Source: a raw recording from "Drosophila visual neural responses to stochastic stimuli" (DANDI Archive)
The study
The authors altered ion channel expression in single cell types of the fly's motion-detection circuit to ask how the timing of excitatory and inhibitory inputs sets the speed tuning of direction-selective T4 (light edges) and T5 (dark edges) neurons.

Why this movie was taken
It is one of many recordings from control and manipulated flies shown visual stimuli. Going by its label (T4T5_GC6f_SloRNAi), this female is a genetic control carrying the slo (slowpoke potassium channel) RNAi transgene with no target cell type. T4 and T5 in the optic lobe of the living fly express GCaMP6f, brighter when calcium rises; two-photon imaging, 930 nm. Left: fluorescence, fixed contrast. Right: dF/F against each pixel's 25th percentile in this clip, -80% (black) to +386% (white). The clip covers 0 to 59.69 s, the first 780 of 12762 raw frames, 4 averaged per frame (about 0.31 s), assuming 13 Hz; the header's 3 Hz is taken to be an error. What was shown during the clip is not stored. Stored frames appear already motion-corrected; black margins and jumps can remain, and 56 raw frames were moved back. Stripes or uniform flicker are probably stray stimulus light. No scale; orientation may be rotated or mirrored; no bleaching correction. Not chosen for its content; may be uneventful.

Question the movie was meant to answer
In a control fly, do T4 and T5 calcium signals change during the session, and where and when?

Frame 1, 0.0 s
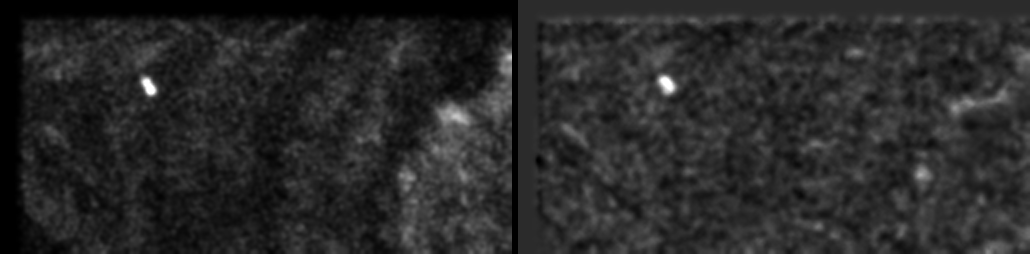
T4 and T5 are the first direction-selective neurons in the fly's motion pathway: T4 dendrites in the medulla read moving light edges, T5 dendrites in the lobula read moving dark edges, and both send axons to the four direction-tuned layers of the lobula plate. Other work shows that each dendrite compares fast and slow inputs from neighbouring points in visual space, so depolarisation, and the calcium entry GCaMP6f reports, is largest for one direction. The study changes ion channels in single cell types to shift the timing of those inputs. Here slo RNAi has no driver target, so BK potassium channels should be intact and the circuit should behave normally.

At the start most of the T4/T5 neuropil is near resting calcium, with dim, faintly banded fluorescence and only grainy dF/F. A brighter rounded territory beside it probably holds denser labelled processes or cell bodies; its brightness alone does not mean activity, although a thin strip along its edge is modestly raised in dF/F, from calcium or slight movement. The exception is one compact spot within the dim neuropil, far above its own baseline. It could be a single active axon terminal or neurite swelling, but a drifting fluorescent particle would look the same in one frame.

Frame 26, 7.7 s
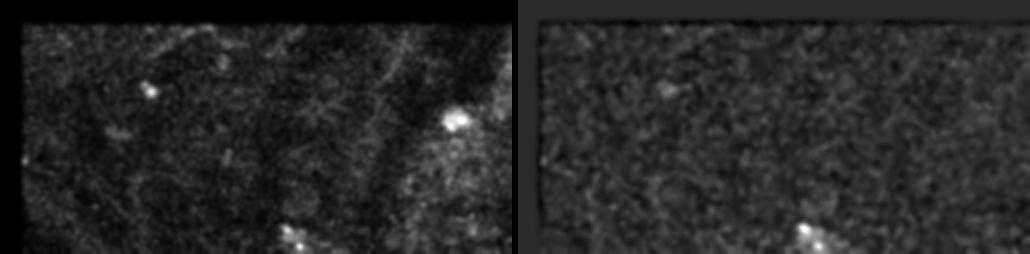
Individual T4/T5 processes show brief, local signals while the surrounding neuropil stays near baseline. One thin, hooked neurite brightens along its length from 0.9 s, peaks near 1.8 s and has largely faded by 3.4 s. At 5.5 s it flares again within one frame, as strongly as before and with a fine side branch, then loses half its signal in roughly half a second and is near baseline by 6.8 s. The rounded territory's bright body stays bright and nearly in place at both peaks, so two bouts of calcium entry into one cell's neurite, each cleared afterwards, fit better than refocusing.

At 7.7 s a cluster of small swellings at the border of the imaged field, faintly visible in the first two seconds, is suddenly far above its baseline. Its neighbours do not brighten, so local calcium entry, probably in axon terminals, fits best. Such sparse activity could be spontaneous or reflect a local stimulus.

The compact spot keeps its place, which argues against a drifting particle; its jump at 3.7 s is partly tissue movement. The rounded territory's edge stays bright without sustained dF/F, so its earlier raised strip was probably movement.

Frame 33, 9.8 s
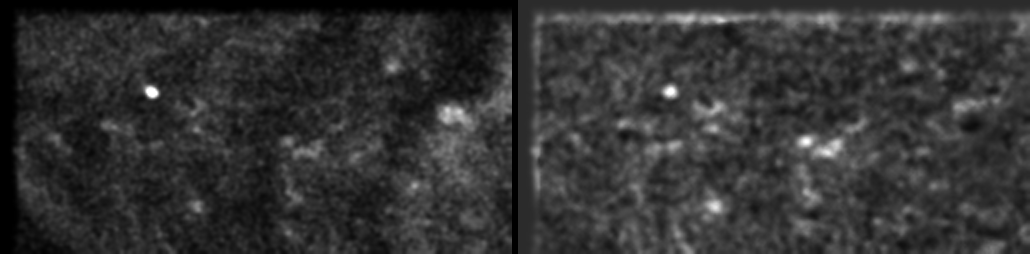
The active terminal cluster probably holds its calcium up for about a second and draws in its neighbours, and the activity then moves on along the same strip of neuropil. At 8.0 s, while the rest of the neuropil is still steady, a diffuse patch beside the cluster also rises. The cluster is still bright at 8.6 s, longer than GCaMP6f usually takes to fade after one brief calcium pulse, so calcium entry probably continued or repeated. The patch fades through 8.9 s and is near baseline by 9.2 s, as clearance would produce, although the rounded territory's bright body dims then too, so a change of depth contributes.

At 9.5 to 9.8 s other swellings rise farther along the strip, and a second group rises near the compact spot. A diffuse glow also begins to build across dim tissue from about 8.6 s, partly perhaps screen light reaching the detector. Terminals in the lobula plate are laid out by position in visual space [PMC5582866], so a bright edge crossing the view could recruit them in this order.

From 8.3 s the tissue shifts, with paired bright and dark dF/F at the territory's edge, so some of the new spots, and the compact spot's brightening at 8.6 s, may be processes entering focus.

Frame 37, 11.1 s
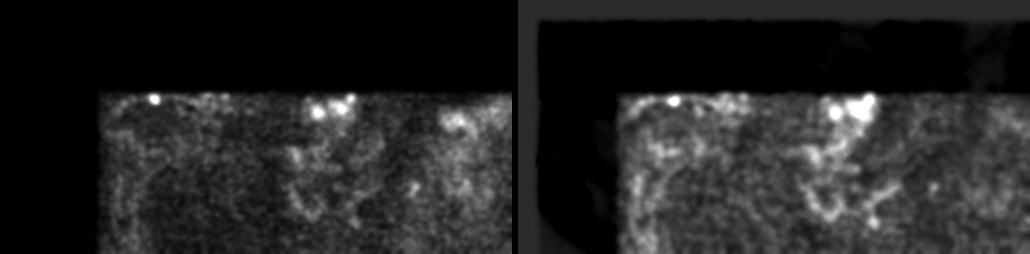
Calcium probably spreads through a row of T4/T5 swellings beside the rounded territory and reaches a new group in the middle of the neuropil, while the brain is also moving. From 9.8 to 10.8 s, swellings along one short column keep returning at nearly the same place, brightest at 10.2 and 10.8 s. At 10.5 s, thinner looping neurites replace some of them. Such alternation within 0.3 s is fast for GCaMP6f clearance, so part of it is probably the tissue moving through the focal plane. A second group near the compact spot stays raised over the same second.

At 11.1 s a large displacement leaves part of the field unsampled, so the black area is not a calcium fall. The loop seen at 10.5 s is visible again, and just beyond it a group of swellings, at baseline until 10.5 s, is now far above it. The order so far, from the cluster at the field's border through the column to this group, covers about 3.5 s and suits a moving edge recruiting retinotopic terminals in turn. A diffuse glow climbs meanwhile; if it is leaking screen light, the scene is brightening, which would favour T4. A new depth could still expose some fine processes, and their persistence once the brain settles would favour calcium.

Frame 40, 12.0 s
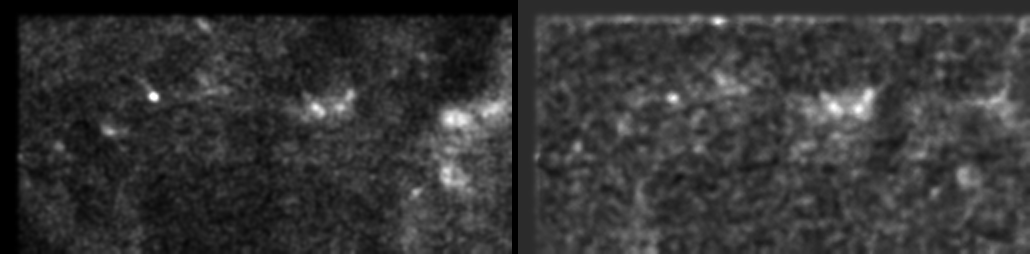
The group of T4/T5 swellings in the middle of the neuropil probably keeps raised calcium for most of a second. It stays far above baseline from 11.1 to 11.7 s, and by 12.0 s, with the field sampled again, it is weaker but still raised at the same place. That persistence favours calcium entry, probably in axon terminals. The drop within 0.3 s fits GCaMP6f decay, but it coincides with the brain's return, so a depth change may contribute.

The thinner processes last less well: the loop below is lost by 11.4 s, and most fine neurites are gone by 12.0 s, so motion probably exposed many of them. One is informative: at 11.4 s a neurite runs through the compact spot, and at 11.7 s it extends toward the swellings. The spot is therefore probably a varicosity rather than debris, though continuity with the swellings is unproven.

In the rounded territory a compact, round body, possibly a soma, stands out at 11.7 and 12.0 s, modestly raised in dF/F; refocusing could explain this.

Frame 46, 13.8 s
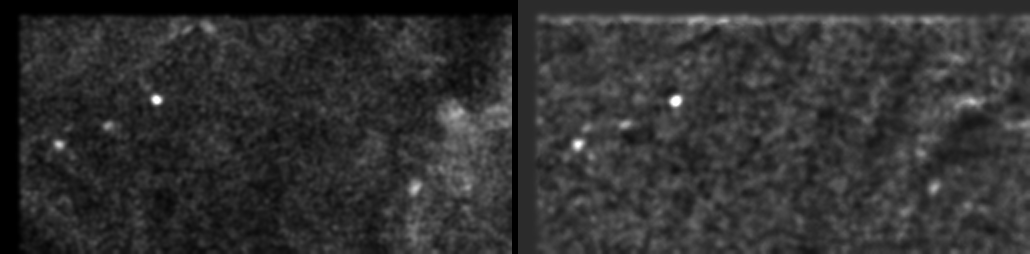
The T4/T5 swellings in the middle of the neuropil probably finish clearing their calcium, and the neuropil returns to rest. They dim in place, clearly weaker at 12.3 s, barely visible at 12.6 s and gone by 12.9 s. This graded loss over several hundred milliseconds fits entry stopping, calcium being pumped out or buffered, and GCaMP6f releasing its calcium. The possible soma in the rounded territory fades over the same period, however, so the brain returning to its usual depth probably contributes. By 13.5 s the mid-neuropil is close to baseline, with no lasting rise after the movement.

The compact spot carries a short tail from 12.3 to 13.5 s, further support for a varicosity on a neurite. At 13.8 s it and a second small spot farther out brighten sharply. Calcium entry could do this, but the rounded territory's edge dims at the same moment, so another depth shift is at least as likely.

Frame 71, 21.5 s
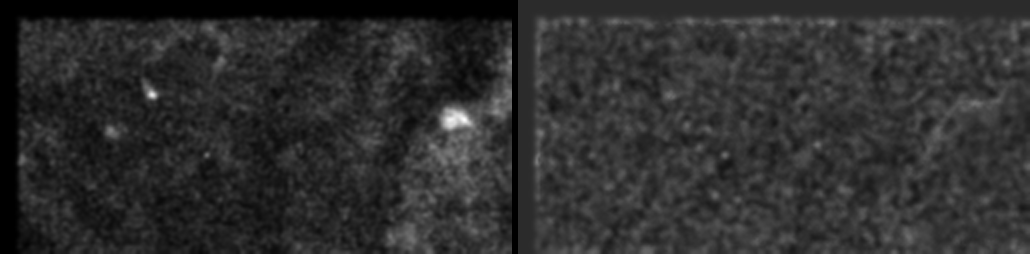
The T4/T5 neuropil stays at rest for these eight seconds, with no population calcium rise and no return of the mid-neuropil swellings. A diffuse glow that had built up during the preceding bout persists until about 19 s and then starts to decline. It adds a similar absolute amount or more in label-poor gaps than in bright tissue, so it is probably screen light rather than calcium. If so, the fly faces a bright but steady scene, and T4 and T5, which need motion, have little to respond to.

The compact varicosity flickers far above baseline until about 17 s, sometimes changing severalfold within a few frames, and settles near baseline from 19.4 s. It brightens when the rounded territory's bright body dims, and falls when that body regains full brightness at 19.4 s. The neurite shifting through focus therefore explains most of its signal, and at 20.3 to 21.5 s it remains visible with little dF/F, so much of its brightness is resting indicator.

The farther spot follows the same opposite pattern to the bright body, including its faint return at 17.8 s. This strengthens the depth-shift explanation for its earlier brightening.

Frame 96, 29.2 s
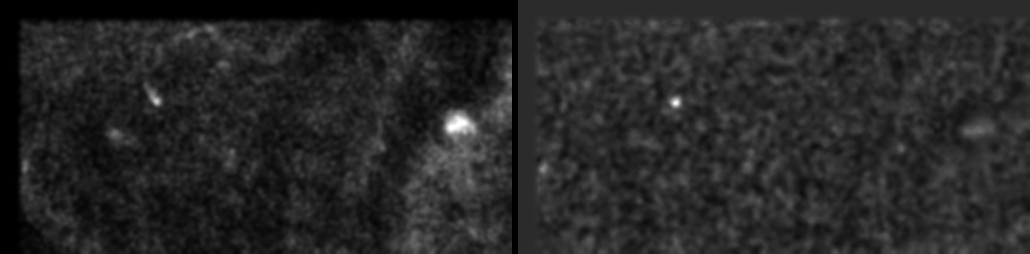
The T4/T5 neuropil leaves rest for a few seconds, with a band of calcium entry beside the rounded territory. At 22.8 s two groups of swellings between the mid-neuropil and the territory are far above baseline, while the territory's bright body is little changed, so calcium entry into axon terminals fits better than a depth shift. By 24.0 s the rise covers a band, strongest at a new patch farther along it that was at baseline until 23.1 s. The bright body dims at 24.0 s, but it is sharp again at 24.3 s with the patch still strong, so the patch is probably calcium. Terminals driven in turn by a moving edge could produce this spread.

The diffuse background glow falls through these seconds instead of rising, reaching its low level by about 27 s. If it is screen light, the scene is darkening, which would favour T5 over T4, though the indicator cannot separate them.

The band is mostly gone by 25.2 s, but the lowest group stays raised and is only faint at 26.8 s. That outlasts a single GCaMP6f transient, suggesting continued or repeated entry. By 28.0 s the neuropil is at rest again. At 29.2 s the varicosity and bright body rise in dF/F as both shift slightly, so movement is likely.

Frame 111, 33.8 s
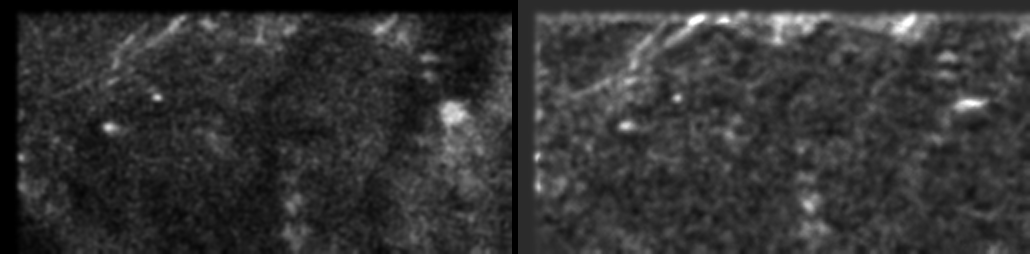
T4/T5 terminals beside the rounded territory probably take up calcium again, repeating an earlier response. They are quiet through 31.4 s, rise at 32.3 s while the territory's bright body is nearly unchanged, peak at 32.6 s and stay raised to 33.8 s, when they form a short chain. Onset without an obvious depth shift and persistence for over a second favour continued or repeated calcium entry.

The activity follows the path of the 7.7 to 9.8 s response about 24.3 s later: a patch at the border of the imaged field first, then swellings farther along the strip. The diffuse background glow starts to climb again at the same point. Recurrence of both favours a repeated visual stimulus over spontaneous activity, and a brightening scene would favour T4.

Other changes are less secure. Isolated spots appear at 30.8 s and are mostly gone by 31.4 s as the bright body also changes, so tissue movement fits. At 33.8 s, long neurites stand out along the neuropil's far edge, but the brain has shifted and the bright body's edge shows strong dF/F. Movement probably exposed them, though calcium could contribute. The varicosity's uneven flicker fits the same shifts.

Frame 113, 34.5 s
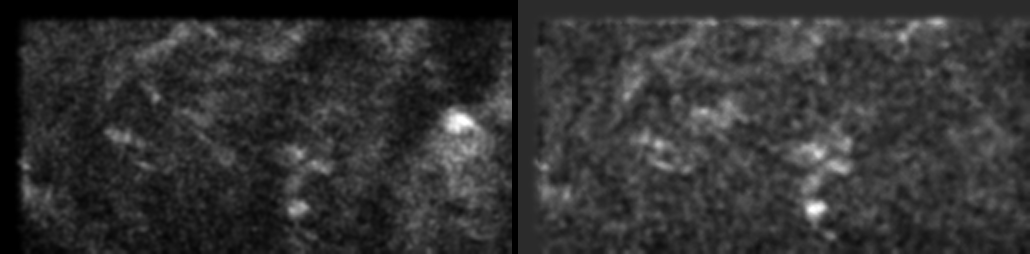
The chain of T4/T5 swellings beside the rounded territory recruits more compartments as calcium entry continues. At 34.2 s its lowest large swelling strengthens and a small spot appears above it. By 34.5 s several swellings beyond that spot are raised, forming a branched chain toward the mid-neuropil, while the lowest stays brightest. The territory's bright body is sharp with little dF/F, so the rise does not follow a displacement. The column active at 9.8 to 10.8 s lay in the same place, so neighbouring terminals activated in turn by a repeated moving edge fit well; one branched axon filling with calcium could look similar.

Movement still contributes. The far-edge neurites are sharp at 34.2 s but blurred and weaker by 34.5 s, and the compact varicosity gives way to short oblique segments, as expected when thin processes pass through focus. A diffuse patch nearer the varicosity also rises at 34.5 s beside a newly visible thin neurite. Refocusing may add to it, but it was raised at this stage of the earlier response too, which favours calcium in a second group of terminals.

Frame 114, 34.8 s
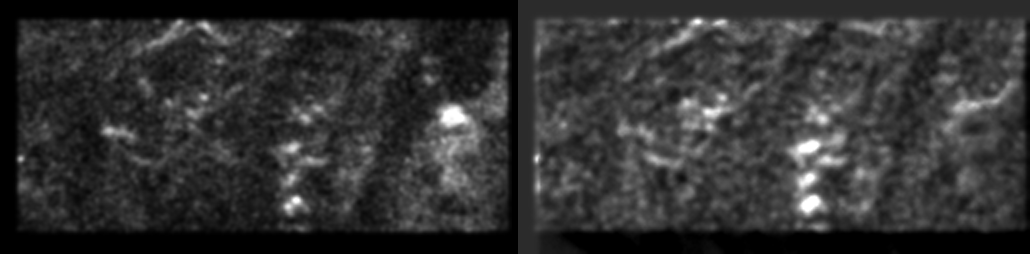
Calcium probably climbs further in the chain of T4/T5 swellings beside the rounded territory. The same compartments seen at 34.5 s are still there, but two swellings above the lowest one have nearly caught up with it, and a weaker group beyond them toward the far edge now stands out. The side branch persists with less gain. Having started at the lowest swelling, the response now extends along the row, while the neuropil between swellings stays near baseline. That fits calcium entry through channels in separate axon terminals or varicosities, either neighbouring cells driven in turn or one branched axon.

Not all of the gain need be calcium. The brain has shifted again and fine neurites look sharper everywhere, so less motion blur would concentrate each swelling's signal. A strip of raised dF/F along the bright body's edge marks the same displacement. The patch nearer the compact varicosity likewise resolves into small spots and keeps rising while the bright body holds its full brightness, which favours active discrete swellings over a change of depth.

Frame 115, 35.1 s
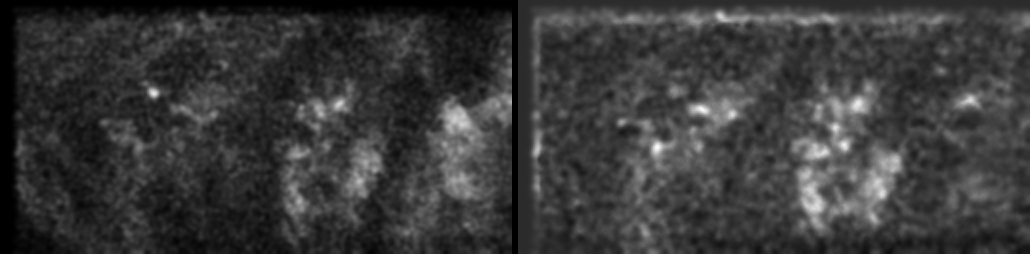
T4/T5 calcium is probably now raised across a wider band of processes beside the rounded territory, the largest active area of the clip so far. The sharp swellings of the chain give way to broader, dimmer ones along nearly the same row, and the group beyond them in the middle of the neuropil brightens, as it did at 11.1 s after the chain's earlier activity. A second large patch rises on the side facing the territory, where only faint texture was raised at 34.8 s. Swellings nearer the varicosity also stay well above baseline. A moving edge recruiting neighbouring terminals could produce this pattern.

The brain has shifted sharply again, however, and the territory's compact bright body has blended into a broader glow. The chain's lower peak therefore cannot be read as calcium clearance, and part of the new patch may be tissue entering focus. The compact varicosity is sharp again, which in this clip goes with the displaced plane, not the usual one. Two observations still favour calcium: the territory, though brighter over a wider area, shows little dF/F, and the activated groups appear in the order seen once before.

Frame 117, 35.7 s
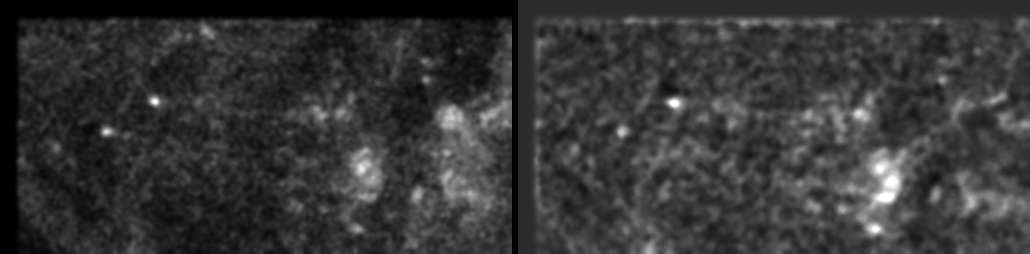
T4/T5 calcium probably becomes concentrated in the patch facing the rounded territory while the rest of the response fades. From 35.1 to 35.7 s this patch strengthens and resolves into three or so touching swellings, with a small separate one beyond them. The original chain is clearly weaker by 35.4 s and near baseline by 35.7 s. The branched group in the middle of the neuropil, in the form it had at 11.1 to 12.0 s, is brightest at 35.4 s and then dims. Different terminals activated in turn could produce this handover, as a moving edge would, with GCaMP6f decaying where entry has stopped.

The brain is still displaced: mid-neuropil processes look streaked, a long neurite appears only at 35.4 s, and at 35.7 s the territory's bright body remains dim while the compact varicosity is unusually bright, the pattern of a shifted plane. The patch's exact brightness is therefore uncertain. The swellings nearer the varicosity fade over the same frames while the plane is still shifted, so their loss need not mean they leave focus, and calcium clearance could explain it.

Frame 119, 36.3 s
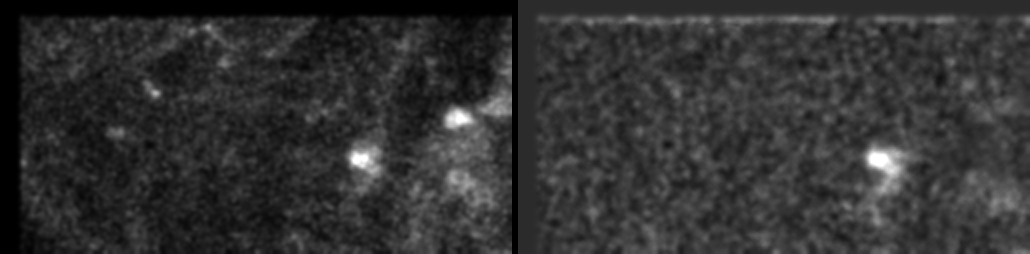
One T4/T5 swelling now probably holds high calcium while nearly all the surrounding neuropil is at rest. The touching swellings facing the rounded territory blur and weaken at 36.0 s. By 36.3 s a single compact swelling, close to where the uppermost one lay, is far above baseline, with a weaker trail through the others' former position.

This is among the clearest evidence for calcium so far. The territory's bright body is compact and sharp again with almost no dF/F, and the varicosity has dimmed to its familiar short-tailed form, so the usual plane has returned while the swelling remains raised.

Continued or renewed calcium entry into one axon terminal, with GCaMP6f decaying in its neighbours, fits best. Refocusing probably exaggerates the dip at 36.0 s and the sharp recovery, so their timing cannot be read as calcium kinetics. The groups in the middle of the neuropil and near the varicosity are now close to baseline. They followed the chain here as they did in the first bout, so clearance after a brief response is at least as likely as loss of focus.

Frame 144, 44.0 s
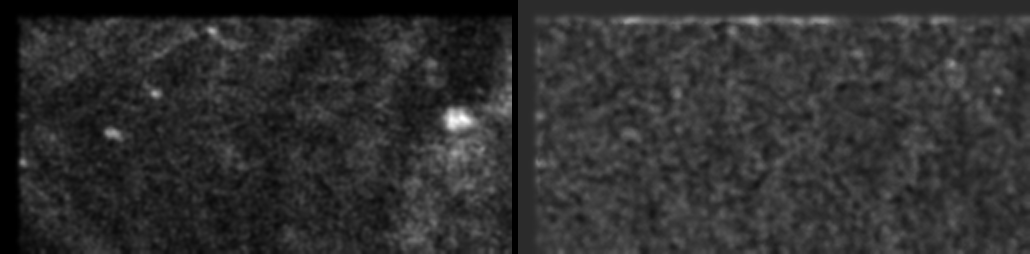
The last active T4/T5 swelling probably clears its calcium within about a second, and the neuropil then rests. Far above baseline at 36.3 s, it is only a faint remnant with a tiny spot below it at 37.5 s, and is gone by 38.8 s. The rounded territory's bright body is compact and bright for most of this loss, so a depth shift is unlikely to explain it. Once entry stops, pumping and buffering lower calcium and GCaMP6f dims, and a decay this quick is normal for that indicator. This strengthens the reading of the response as calcium.

No swelling group becomes active again through 44.0 s. The diffuse background glow stays high and level throughout, as it did after the first bout, so the fly probably faces a bright, unchanging scene. T4 and T5 answer motion rather than steady light, so rest is the expected state. From 39.1 to 43.1 s the bright body repeatedly dims and recovers, so the brief edge signals and the sharp varicosity at 42.8 s are probably movement through focus. By 44.0 s the body and far-edge neurites again look much as at 38.8 s, and dF/F is nearly flat, so that movement left no lasting calcium rise.

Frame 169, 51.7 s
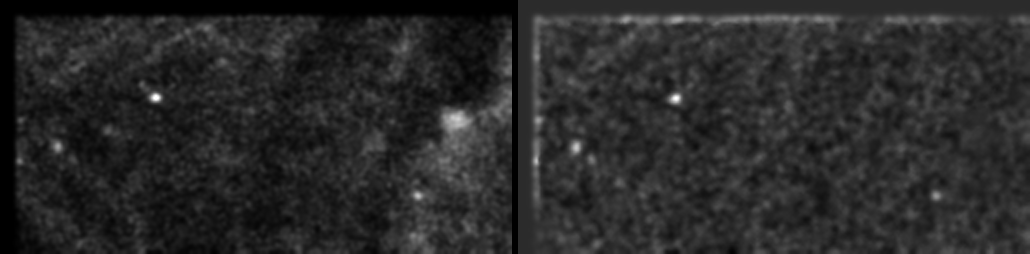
T4/T5 processes beside the rounded territory take up calcium in one strong bout lasting about two seconds, after staying at rest through 46.8 s. Swellings rise from 47.4 s and by 48.0 s form a branched, touching cluster far above baseline. By 48.3 s calcium is also high in a patch at the cluster's end, along the band, and at 48.6 s this patch outlasts the fading cluster. The territory's bright body stays bright throughout, so a depth shift alone is unlikely, and calcium entry passing between neighbouring axon terminals, or one terminal's branches, fits best.

The same patch was active at 24.0 to 24.3 s, again late in its bout, and the diffuse background glow is falling now as it was then. A repeated darkening stimulus, such as a moving dark edge acting on T5, would explain this better than spontaneous activity.

By 49.2 s the cluster has almost gone though the bright body is still sharp, so calcium clearance and GCaMP6f decay are likely. A group at the border of the imaged field lights up then and fades over the next second, while fine neurites that stand out elsewhere suggest some movement. At 50.5 s the neuropil is again near rest. The isolated spots at 51.7 s appear as the bright body dims, so refocusing is the likelier cause.

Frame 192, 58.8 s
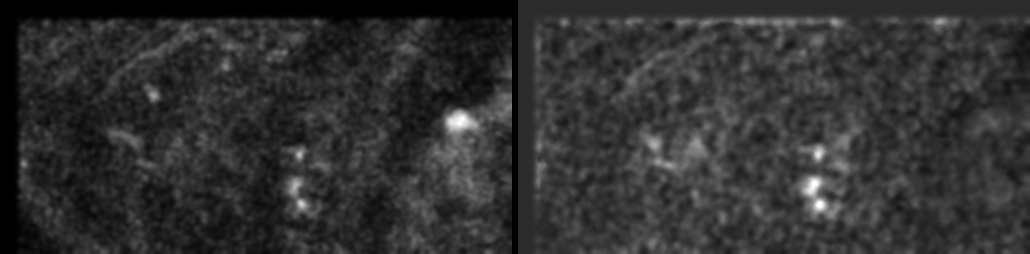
T4/T5 neurons probably enter another bout of calcium entry after several seconds at rest. By 54.2 and 55.4 s dF/F is almost flat. At 56.3 s two separate groups rise modestly: small swellings in the mid-neuropil and a patch nearer the rounded territory, at the border of the imaged field. The territory's bright body stays compact, so calcium entry into axon terminals fits this onset better than refocusing. The border patch also began the bouts at 7.7 and 32.3 s, about 24.3 s apart, and the diffuse glow again starts to climb. A regularly repeated brightening stimulus is therefore the likeliest driver.

The brain then shifts. At 57.5 s the bright body nearly vanishes and scattered spots appear, so that frame cannot show which terminals are newly active. By 58.2 s the body is sharp again, and from then to 58.8 s a short column of swellings, farther along the strip than the earlier patch, is far above baseline. It lies where the column at 9.8 to 10.8 s and the chain at 34.5 s lay, so the sequence of terminals is repeating too.

The mid-neuropil group is replaced by a diffuse patch and short neurites farther from the territory, and a long far-edge neurite stands out, so a residual depth difference probably contributes there.

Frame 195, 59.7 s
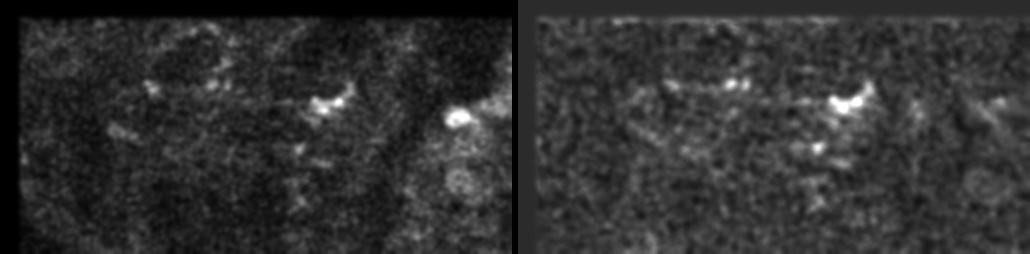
T4/T5 calcium entry passes from one set of axon terminals to the next. The three-swelling column stays far above baseline at 59.1 s. By 59.4 s its lower two swellings weaken while the uppermost stays strong, and a branched cluster of touching swellings, near baseline 0.3 s earlier, rises just beyond them toward the far edge. At 59.7 s the cluster is still strong, the uppermost swelling is dimmer and the lower ones are faint. Fast onset beside graded decay fits new calcium entry while GCaMP6f dims where entry has stopped. The cluster has the form seen at 11.1 to 12.0 s and at 35.4 s, each time after the column, so a repeated edge crossing neighbouring receptive fields explains this order better than separate spontaneous bouts.

The rounded territory's bright body stays compact throughout, so refocusing alone is unlikely. Still, the brain shifts at 59.1 s, and a ring-shaped profile appears in the territory at 59.7 s, probably a soma with an indicator-poor nucleus entering focus. Two small spots nearer the far edge also rise from 59.4 s. The same zone was active alongside this cluster in both earlier bouts, which favours calcium there as well.

